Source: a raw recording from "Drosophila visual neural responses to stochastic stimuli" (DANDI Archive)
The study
The authors alter ion channel expression in single cell types of the fly motion-detection circuit and ask how the timing of excitatory and inhibitory inputs sets the speed tuning of the direction-selective T4 (light-edge) and T5 (dark-edge) neurons.

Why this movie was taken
It is one of many recordings comparing manipulated and control flies. By its label, this female is a genetic control with the cacophony calcium-channel RNAi transgene but no target cell type. T4 and T5 express GCaMP6f (brighter when calcium rises) and are imaged by two-photon microscopy (930 nm) in the living optic lobe. Left: fluorescence. Right: dF/F against each pixel's 25th percentile in this clip, black -31.3% to white +683.9%. The session included sine-wave gratings, but what was shown during this clip, and when, is not stored. It covers 0 to 59.69 s (raw frames 1-780 of 12762), four raw frames averaged per frame, about 0.31 s apart if the stated 13 Hz is right (the series header says 3 Hz). Frames appear already motion-corrected, so black margins and jumps may be artefacts; stripes or uniform flicker are probably stray stimulus light. Scale and orientation unknown; no structures are labelled.

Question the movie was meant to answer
Where and when does calcium change in T4/T5 neurons of this control fly during the visual session?

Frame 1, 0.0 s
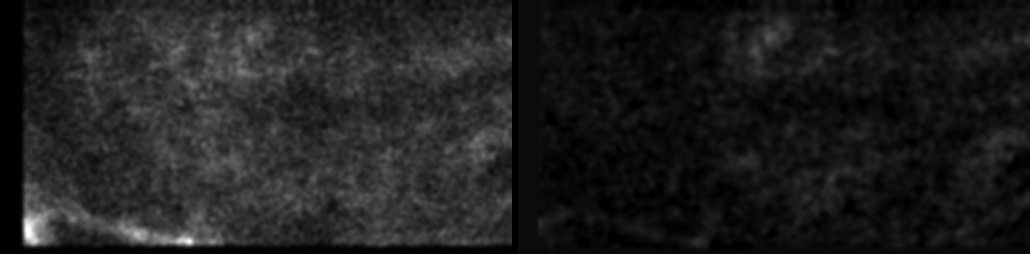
T4 and T5 neurons are the first strongly direction-selective cells in the fly's visual motion pathway. From other work, T4 dendrites in the medulla pool light-edge inputs and T5 dendrites in the lobula pool dark-edge inputs. Excitation and inhibition from neighbouring points in space arrive with different delays, so motion one way drives the cell and motion the other way is suppressed. Their axons end in four lobula plate layers, one per preferred direction. Cacophony is the pore-forming subunit of the calcium channel that triggers transmitter release, so knocking it down in an input neuron should alter that cell's signalling. Here no cell type is targeted, so this fly should show the intact circuit's responses as GCaMP6f calcium signals.

At the start, most of the T4/T5 neuropil is near its resting calcium: GCaMP6f glows dimly and diffusely, as expected from densely packed fine neurites, and dF/F is low. One small patch in the upper neuropil is modestly elevated, with a fainter one near the far right edge, so a few local groups of neurites may already be active or decaying from earlier activity. The bright band along the lower left border shows little dF/F, so it is probably dense expression or autofluorescent tissue rather than strong activity.

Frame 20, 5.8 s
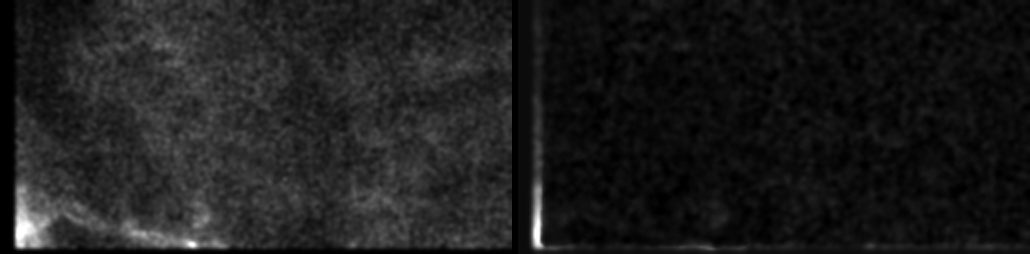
The T4/T5 neurites settle to resting calcium and stay there. The patch of raised calcium in the upper neuropil and the fainter one at the far right are gone by 0.9 s, which supports the idea that they were the tail of earlier activity: GCaMP6f typically decays within several hundred milliseconds once calcium entry stops. A faint patch in the lower central neuropil at 0.9 s is lost by 1.8 s, so at most a few neurites there were briefly active. From then to 5.8 s, dF/F inside the neuropil stays low and grainy.

In other work, T4 and T5 fire little calcium signal without motion in their preferred direction, so this quiet probably reflects a blank or static screen, though motion these particular neurites ignore is also possible. The strong dF/F along the left and lower borders follows the shifting image margin, so it is not a calcium response.

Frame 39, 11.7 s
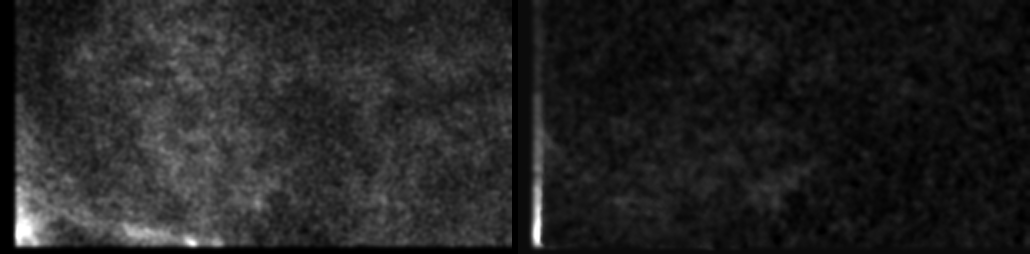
Small groups of T4/T5 neurites become active briefly, and then a calcium signal begins to move through the neuropil. A compact patch in the upper neuropil rises from 7.4 s, peaks at 8.3 s and is gone by about 9.5 s, while a fainter patch lower in the central neuropil shows only at 8.3 to 8.6 s. Such small, short-lived signals fit calcium entry into a few neurites, either spontaneous or driven by a local light change.

After quiet at 9.8 and 10.8 s, a very faint rise appears in the upper neuropil on the border band's side at 11.1 s, and at 11.4 s a broader patch of neurites lights up between there and the band. By 11.7 s that patch has faded and the clearest activity has stepped to a lower central group farther from the band, with a weak patch in the upper neuropil and a diffuse streak rising beside the band. The opposite side of the neuropil stays near rest. Neighbouring groups lighting up one after another already suggest sequential recruitment, and the band hardly moves, so drift is an unlikely cause. What drove it is not recorded.

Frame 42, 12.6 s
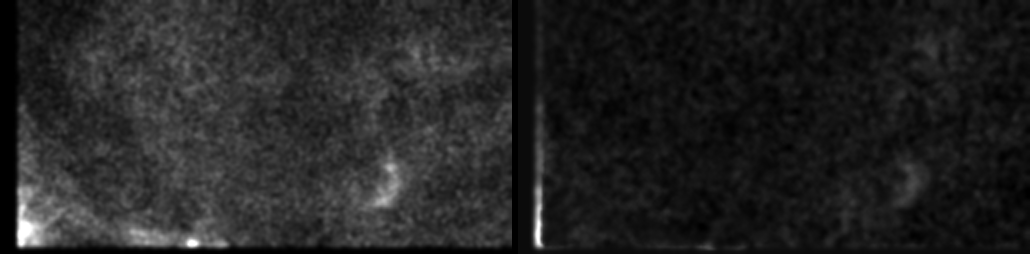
The calcium signal that began at 11.4 s now travels on through the T4/T5 neuropil. The lower central group active at 11.7 s gives way to a broader group at 12.0 s, then to neurites farther from the bright border band at 12.3 s, and to a compact, brighter arc at 12.6 s, as each earlier site falls back toward rest. The border band barely moves, so tissue drift cannot easily explain the sequence.

From other work, the optic lobe is columnar and retinotopic (PMC5582866), so an edge crossing the eye would recruit neighbouring columns in turn. That is the likeliest cause here, though the stimulus is not recorded. A fainter patch in the upper neuropil shifts the same way, perhaps in another layer or compartment of the same map, such as dendrites versus axon terminals.

The diffuse streak that rose beside the band at 11.7 s has faded by 12.6 s, so it too was brief. Each group is active for only a few tenths of a second, so local, sequential recruitment describes the response better than a shared rise.

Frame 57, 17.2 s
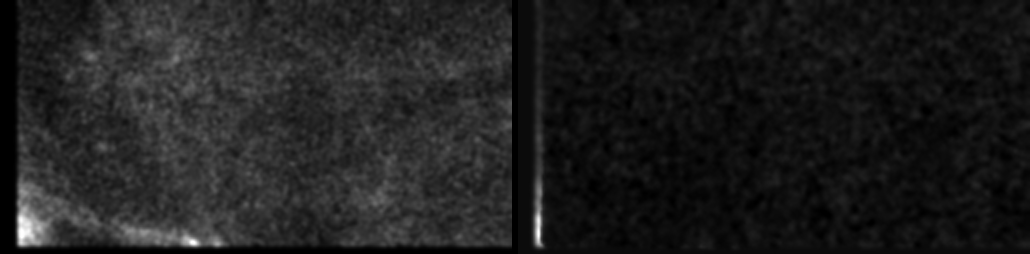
The travelling calcium signal reaches its strongest point, completes its pass, and the T4/T5 neuropil returns to rest. At 12.9 s the arc active at 12.6 s gives way to an oblique strip of neurites farther from the border band, the brightest activity of the pass so far. At 13.2 s the active strip has moved on to the far edge of the imaged area, and at 13.5 s only a smaller group there remains. That group is nearly gone by 13.8 s, and dF/F stays low through 17.2 s. The faint arc still visible in raw fluorescence has almost no dF/F, so it probably reflects denser GCaMP6f-expressing neurites at resting calcium rather than lingering activity.

This supports sequential recruitment: each group is active only briefly, and its signal clears in under a second, as expected for GCaMP6f after calcium entry stops. A single pass of about 2 s, followed by more than 3 s of quiet, fits one edge or bar crossing the retinotopic map better than a continuously drifting grating, which should recruit columns repeatedly. The stimulus could, however, have continued into columns outside the field.

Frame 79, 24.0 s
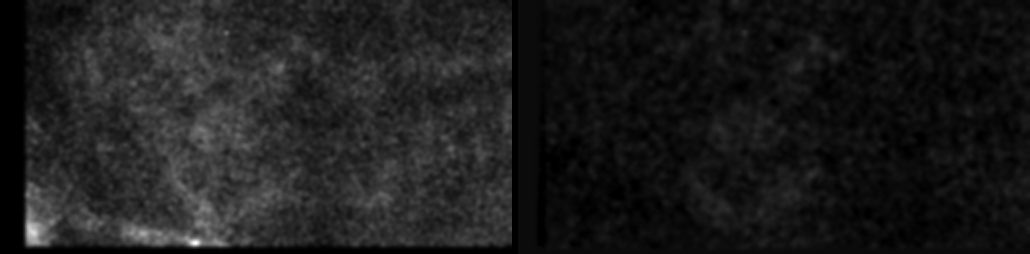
After about 9 s at resting calcium, a second response begins abruptly in T4/T5 neurites of the upper neuropil, on the border band's side. A branched group lights up at 23.1 s, is brighter at 23.4 s with its peak toward its lower end, and has mostly faded by 23.7 s. It brightens in raw fluorescence as well as in dF/F while the rest of the neuropil stays near rest, so this is local calcium entry, probably in the processes of a few strongly driven cells.

Activity then moves away from that group and weakens. At 23.7 s it is a small spot in the upper neuropil and a diffuse patch below, and by 24.0 s a curved group just above the end of the band, a broader central patch and a small upper group. Separate sites active at once fit one visual feature driving matching columns in different layers or compartments, though scattered columns responding to an extended pattern would look similar.

The order resembles the first pass, which also began on this side about 12 s earlier, so the stimulus may be repeating. The image margin shifts by 24.0 s, but the band itself stays nearly in place, so a focus change is unlikely to create the response.

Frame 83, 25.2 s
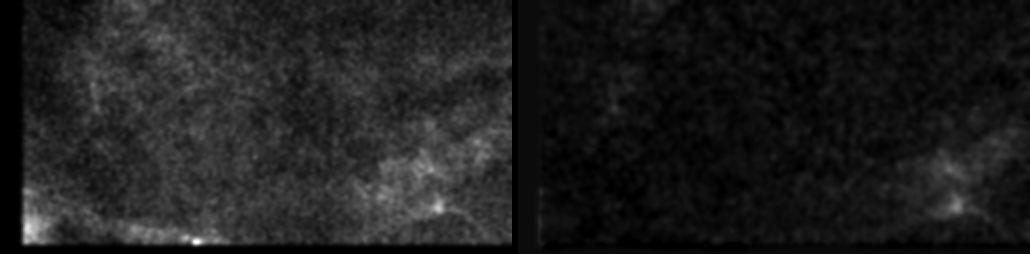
The response that began in the upper neuropil at 23.1 s is now a second travelling calcium signal: successive groups of T4/T5 neurites light up across the lower neuropil, moving away from the border band at a fairly steady pace. The central and upper groups fade by 24.3 s, while the lower active group shifts outward every 0.3 s and strengthens sharply at 25.2 s. The border band stays in place, so drift or refocusing is an unlikely cause.

The direction matches the pass about 12 s earlier, which favours a repeated moving edge or bar over spontaneous activity, though the stimulus times are unknown.

At 25.2 s the strongest calcium sits in a compact spot with a thin process leading away, beside a broader active patch that reaches toward the far edge. The spot is probably a neurite branch point or thicker process of one or a few strongly driven cells, and the patch a mesh of finer arbors. A faint rise also reappears in the upper neuropil near where this pass began.

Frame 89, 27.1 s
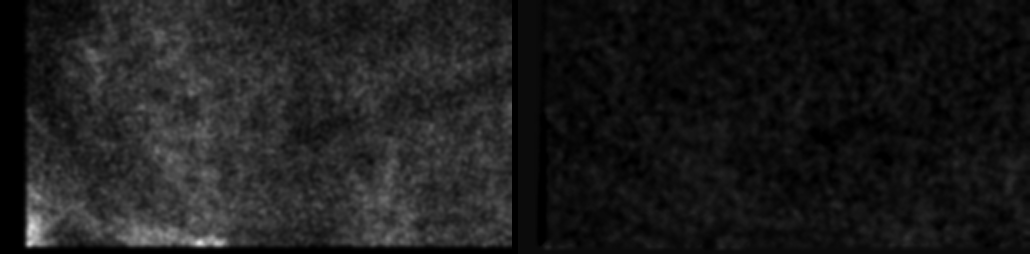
The second travelling calcium signal ends, and the T4/T5 neuropil returns to rest. By 25.5 s the broad mesh of active neurites has mostly faded, while the compact spot and its thin process remain weakly active in the same place. Both are nearly gone by 25.8 s, and dF/F stays low and grainy through 27.1 s. The spot also disappears from raw fluorescence, so it was bright mainly because calcium was high, not because expression is dense there. It probably outlasts the mesh because it was more strongly driven or because a thicker process clears calcium more slowly.

Only a faint trace remains at the far edge at 25.5 s and nothing new follows, so the moving feature has probably passed beyond the imaged columns or stopped. From its start in the upper neuropil at 23.1 s to fading, this pass lasts about 2.5 s, and the same columns of the lower neuropil were crossed about 12.3 s after the first pass, which strengthens the case for a repeated stimulus. The faint upright strands at 27.1 s show little dF/F and are probably resting neurites, perhaps brought out by a slight focus change.

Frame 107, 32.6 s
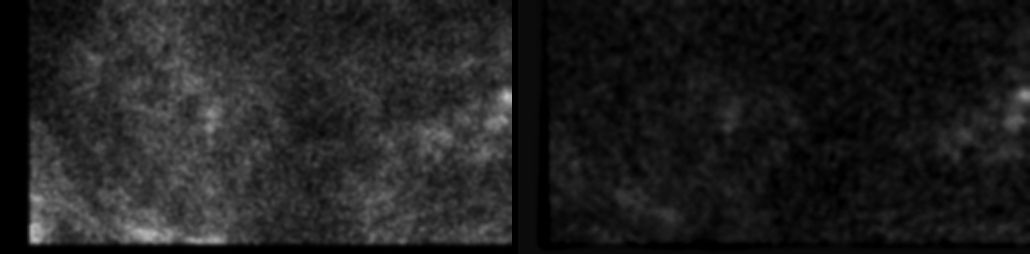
After more than 6 s without a travelling signal, T4/T5 neurites at the edge farthest from the border band become active. At 32.6 s calcium rises there within one 0.3 s step: two compact spots with a broader, weaker mesh beside them, bright in raw fluorescence as well as dF/F. The faint patches in the central neuropil and the arc near the band behave differently. They build up slowly from about 30.8 s while the band's fine texture changes, so refocusing onto resting, GCaMP6f-rich neurites is likelier there than a response.

The far edge is where the first pass ended, and this response comes about 9.5 s after the second outward pass began. It therefore does not simply repeat the 12 s interval. Motion in another direction could now be driving a different part of the map or a different T4/T5 subtype. The direction is still open, since only one active step is visible.

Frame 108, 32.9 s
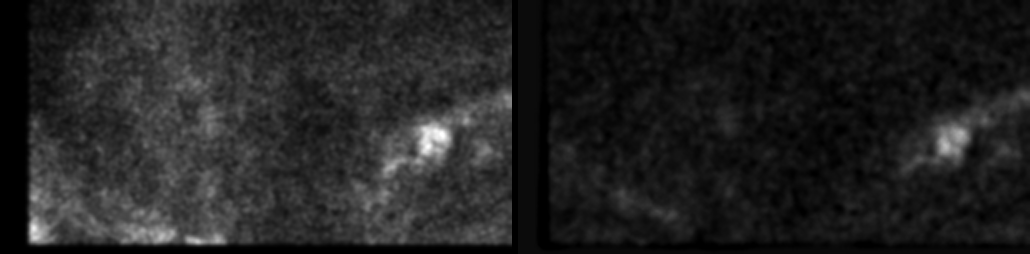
Calcium now rises steeply in one compact group of T4/T5 neurites, just inward of the far-edge spots active at 32.6 s. Those edge spots weaken only slightly, while the mesh beside them becomes a bright, lobed cluster within about 0.3 s, the strongest signal so far. Thinner active processes reach from it toward the border band and back toward the far edge. They are probably branches of one or a few strongly driven cells, or of neighbouring cells recruited together.

The strongest activity has therefore stepped toward the border band, opposite to the two earlier passes. This weakens the idea of a late stage of a same-direction pass and favours motion in another direction. Opposite motion would be expected to drive a different T4/T5 subtype, so different arbors might be responding. One step cannot establish a wave, though, and the mesh may simply have peaked later in place. The faint arc near the band stays raised at about the level it had before this response, which fits its slow change with focus better than a part in the sequence.

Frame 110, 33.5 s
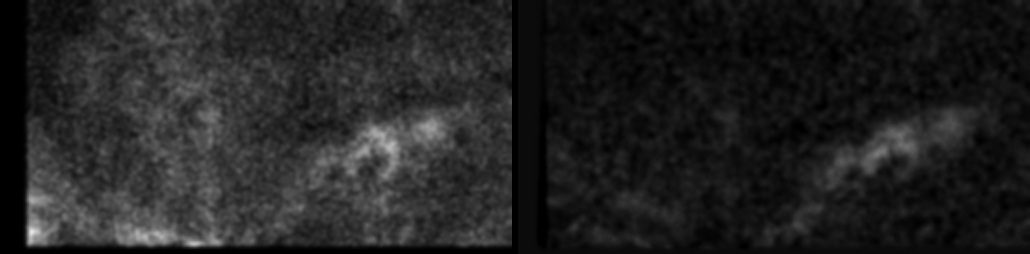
The active zone keeps moving toward the border band, so the T4/T5 neurites are carrying a wave opposite to the two earlier passes. The cluster that peaked at 32.9 s is still strong at 33.2 s, while the thin process beside it brightens and a diffuse mesh appears farther inward. By 33.5 s the cluster has dimmed sharply and calcium is highest in an arch of neurites on the inward side, with weaker activity continuing toward the lower edge. This makes a late peak in place unlikely and strengthens the case for motion in the opposite direction.

The active groups line up along one oblique strip, so successive columns within a single layer are probably being recruited, perhaps by a different direction subtype from before; layer identity cannot be read here. The arch probably consists of arbors curving around unlabelled or inactive profiles. The faint arc near the band dims slightly as the wave approaches, so its raised level so far is not part of this sequence and may reflect focus.

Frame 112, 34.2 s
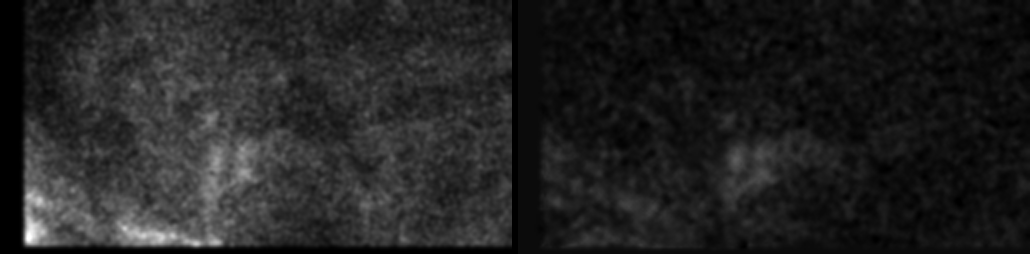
The reverse wave in the T4/T5 neurites runs on toward the border band, weakening as it goes. By 33.8 s calcium in the arch has dropped to a faint trace while a new group lights up on its inward side. By 34.2 s the arch and the far edge are near rest, and the active zone has reached two short, upright strands above the end of the band, with a weak mesh trailing behind. The arc beside the band, dimming until now, begins to brighten again.

From the far edge to these strands takes about 1.6 s, close to the 1.8 s the first outward pass took over a similar stretch, so a feature moving the opposite way at a comparable speed is likely. The weaker signal may mean fewer responding neurites in this plane or weaker drive.

The strands lie near the lower central neuropil that the outward passes crossed early on, so this region appears to respond to both directions. That would fit intermingled dendrites of different subtypes, or adjacent lobula plate layers not resolved here. The upright strands, probably columnar processes, now show raised dF/F, unlike the resting ones at 27.1 s.

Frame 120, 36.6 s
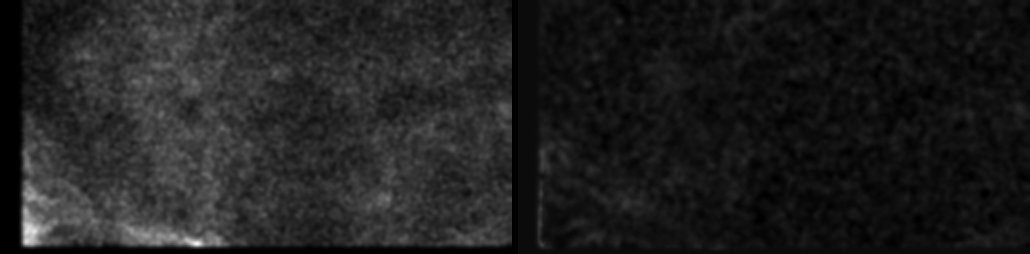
The reverse wave in the T4/T5 neurites reaches the border band and then ends. By 34.5 s the two upright strands active at 34.2 s have lost most of their calcium, leaving a weak, diffuse mesh. At the same moment the arc alongside the band rises to its peak, with a small bright spot, then begins to fall within 0.3 s. That brief peak comes just after the strands, so the arc is probably the wave's last stop. The mesh is nearly gone by 35.1 s. This rapid loss fits brief calcium entry as a feature passes, followed by clearance.

The arc also carries a slower component. It was already raised before the wave arrived and returns close to baseline only by 36.6 s, following the band's edge, where slow refocusing can raise dF/F. Its short peak and its slow background therefore probably have different causes, although focus may contribute to both.

No new group lights up through 36.6 s, so the pass was a single sweep, more like an edge or bar than a sustained grating.

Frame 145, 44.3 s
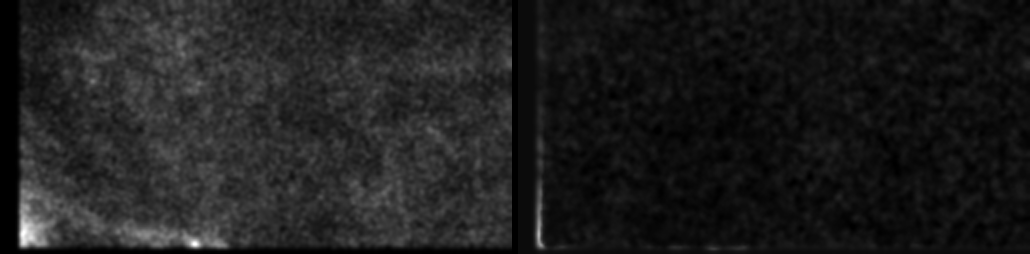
The T4/T5 neuropil stays at resting calcium for most of this interval. The exception is a small upright group of neurites in the upper neuropil, active mainly at 37.5 to 37.8 s in both raw fluorescence and dF/F, with a weak spot below it lingering to about 39.4 s. It stands alone with no neighbours recruited in turn, so it is probably spontaneous or locally driven calcium entry in a few neurites, like the brief upper patch around 8 s.

Had the outward wave kept its 12.3 s interval, a third pass would have begun near 35.4 s, but none appears in any frame of this interval. A fixed-period repeat is therefore unlikely; interleaved directions or conditions with rests between would fit better.

Fine strands in the border band sharpen and blur with little dF/F, so small focus shifts alone can change how it looks. The arc beside the band has settled to its baseline.

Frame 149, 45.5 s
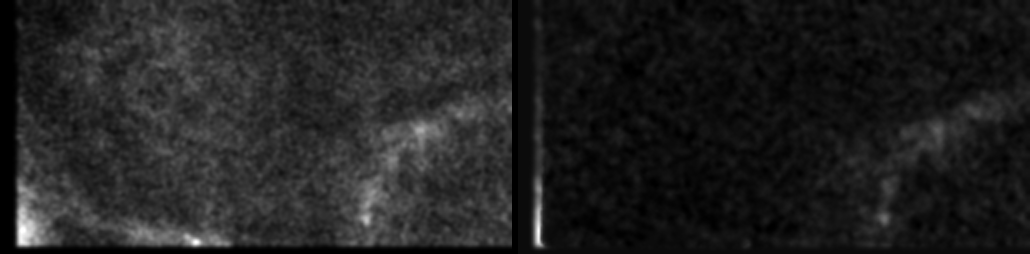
The T4/T5 neurites give a new response after about 8 s of quiet, and this time a long strip of them becomes active nearly together. Calcium rises first in a compact group at the far edge at 44.9 s, with a weak mesh just inward. By 45.2 s separate groups are active all the way down to the lower border, and by 45.5 s they join into a curved band, strongest at its bend.

The start at the far edge, about 12.3 s after the reverse wave's onset, matches the spacing of the two outward passes and could mean the reverse stimulus is repeating. Near-simultaneous recruitment along the strip, however, fits an edge lying roughly parallel to that row of columns, or one layer driven by an extended feature. The spot at the lower end stays put while activity shifts slightly inward near the bend, so any travel is still uncertain. The border band hardly moves, so drift is an unlikely cause.

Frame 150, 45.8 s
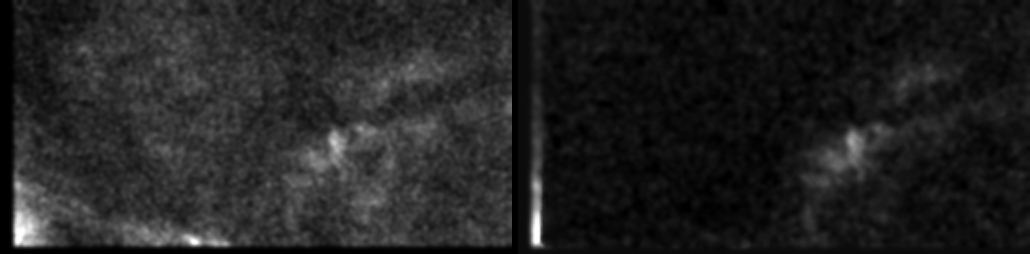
The T4/T5 activity is travelling after all. Within about 0.3 s the curved row of active neurites hands over to a new row closer to the border band, while the previous bend and the spot at its lower end fall nearly to rest. Calcium now peaks in a compact, upright group with a lobed mesh on its inward side, and a faint group near the lower border is also active farther inward. The border band stays in place, so the neurites are being recruited in turn rather than drifting.

The direction matches the reverse wave at 32.6 to 34.2 s, which favours a repeat of that motion. Several sites along a row advance together, as expected for an extended edge crossing many columns of the retinotopic map.

A separate elongated group also lights up above the main strip, across a dimmer gap. It could be the upper part of the same front, or matching columns in another layer or compartment. The outer arm remains weakly active, probably because its calcium is still clearing.

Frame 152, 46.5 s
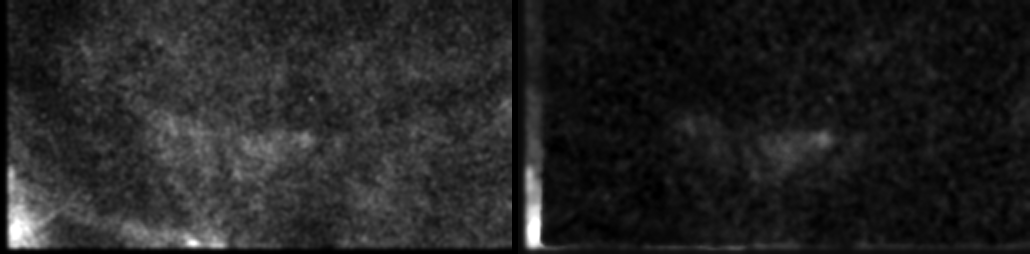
The reverse wave keeps advancing toward the border band, and its calcium signal weakens and becomes more diffuse. At 46.2 s the upright group of T4/T5 neurites is still active but dimmer, while the mesh on its inward side broadens. By 46.5 s the upright group has nearly cleared. Calcium is now highest in a smaller spot and lobed mesh farther inward, with a second, fainter group well ahead. The border band barely moves while the active zone shifts much farther, so drift cannot explain the step.

The path, duration (about 1.6 s so far) and fading resemble the pass that began at 32.6 s, strengthening the case for a repeated stimulus. The fading probably reflects weaker drive or fewer responding neurites in this plane, though a slight focus change may contribute.

The upper elongated group falls almost to rest by 46.2 s, before the main strip does, so it probably belongs to a separate set of arbors or leaves only a weak trace of the same front.

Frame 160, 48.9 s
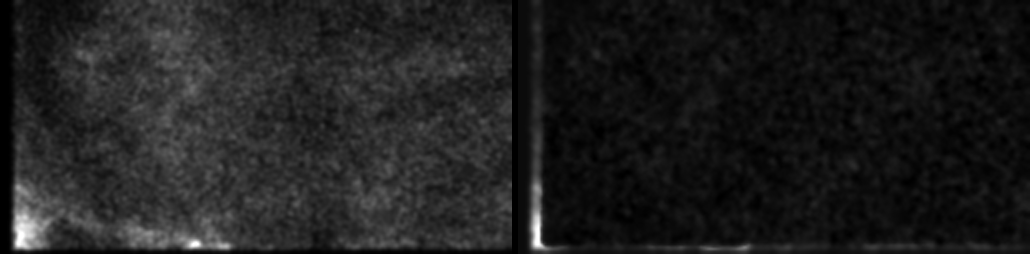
The reverse wave makes further inward steps and then ends. By 46.8 s the T4/T5 neurites that led the front at 46.5 s have fallen to rest, and the faint group ahead of them has become a brighter oblique cluster, nearly as strong as the group before it. A small strand group also lights up above this cluster.

The upper neuropil then carries its own sequence toward the border band's side. The strand group of 46.8 s gives way at 47.1 s to a group farther along, with a branched group already rising, and by 47.4 s the branched group is the strongest while the oblique cluster is almost quiet. Because each step is about 0.3 s and in the wave's direction, these are probably columns reached in turn in another layer or compartment of the map. The branched group partly overlaps the neurites that opened the second outward pass at 23.1 s, so that part of the map appears to be reached by both directions.

The branched neurites stay faintly visible until 48.6 s with little dF/F, so they are mostly at resting calcium by then. A weak trace at the oblique site also clears, and the neuropil is at rest by 48.6 to 48.9 s. Sequential activity lasting about 2.5 s, then silence, again suggests a single moving feature.

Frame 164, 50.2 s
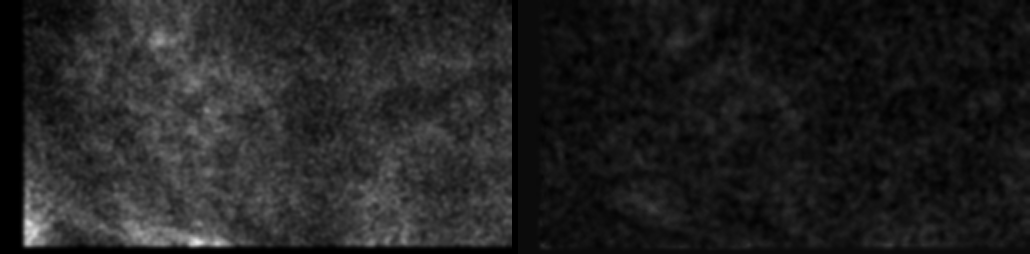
The T4/T5 neuropil stays close to resting calcium, with only weak, local activity and no travelling signal. A small group of neurites in the upper neuropil brightens at 49.2 s with a slight rise in dF/F, dims by 49.8 s and is faintly visible again at 50.2 s. It is probably low-level calcium entry in a few neurites, spontaneous or weakly driven.

Faint patches also appear in the central neuropil at 49.8 s, then by 50.2 s a slightly clearer one lies just above the border band, where the arc was raised during the reverse wave at 32.6 s. These could be the first, weak recruitment of another response. However, the tissue drifts over this interval, and fine strands near the band have already changed with focus alone, so calcium entry is not established. Neighbouring groups lighting up in turn would be needed to call it a new pass.

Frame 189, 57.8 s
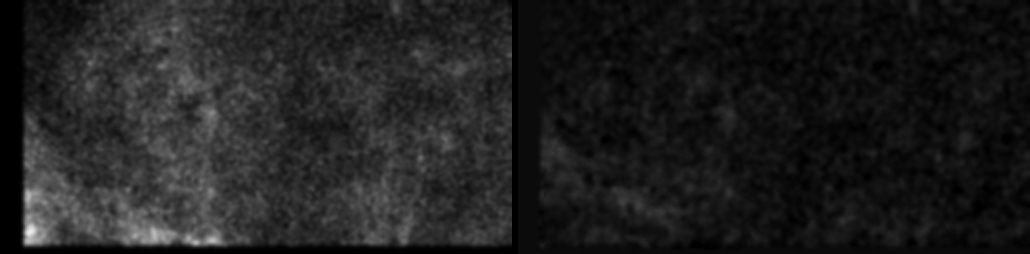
The T4/T5 neuropil stays mostly near resting calcium, with a weak, slow rise and no wave. From 50.2 s dF/F climbs gradually in the streak alongside the border band, in a curved group above the end of the band and in a few central strands. All are highest around 52 to 53.5 s, and the curved and central groups are fainter by 54.2 s and near baseline by 55.4 s. They stay in place throughout, and no group farther out is recruited in any frame between, so this is not a pass like those before.

The rise lasts about 4 s, far longer than the few tenths of a second for which a site is active in a wave. Over the same seconds the band's edge spreads and its texture changes most, recovering in part as the signals fall. Slow tissue drift or refocusing onto resting, GCaMP6f-rich neurites is therefore likelier than calcium entry, so the patch at 50.2 s was probably not the first recruitment of a new response. The streak weakens around 56 s and is raised again by 57.8 s, as expected if the plane moves back and forth; a weak visual response hidden beneath it cannot be excluded.

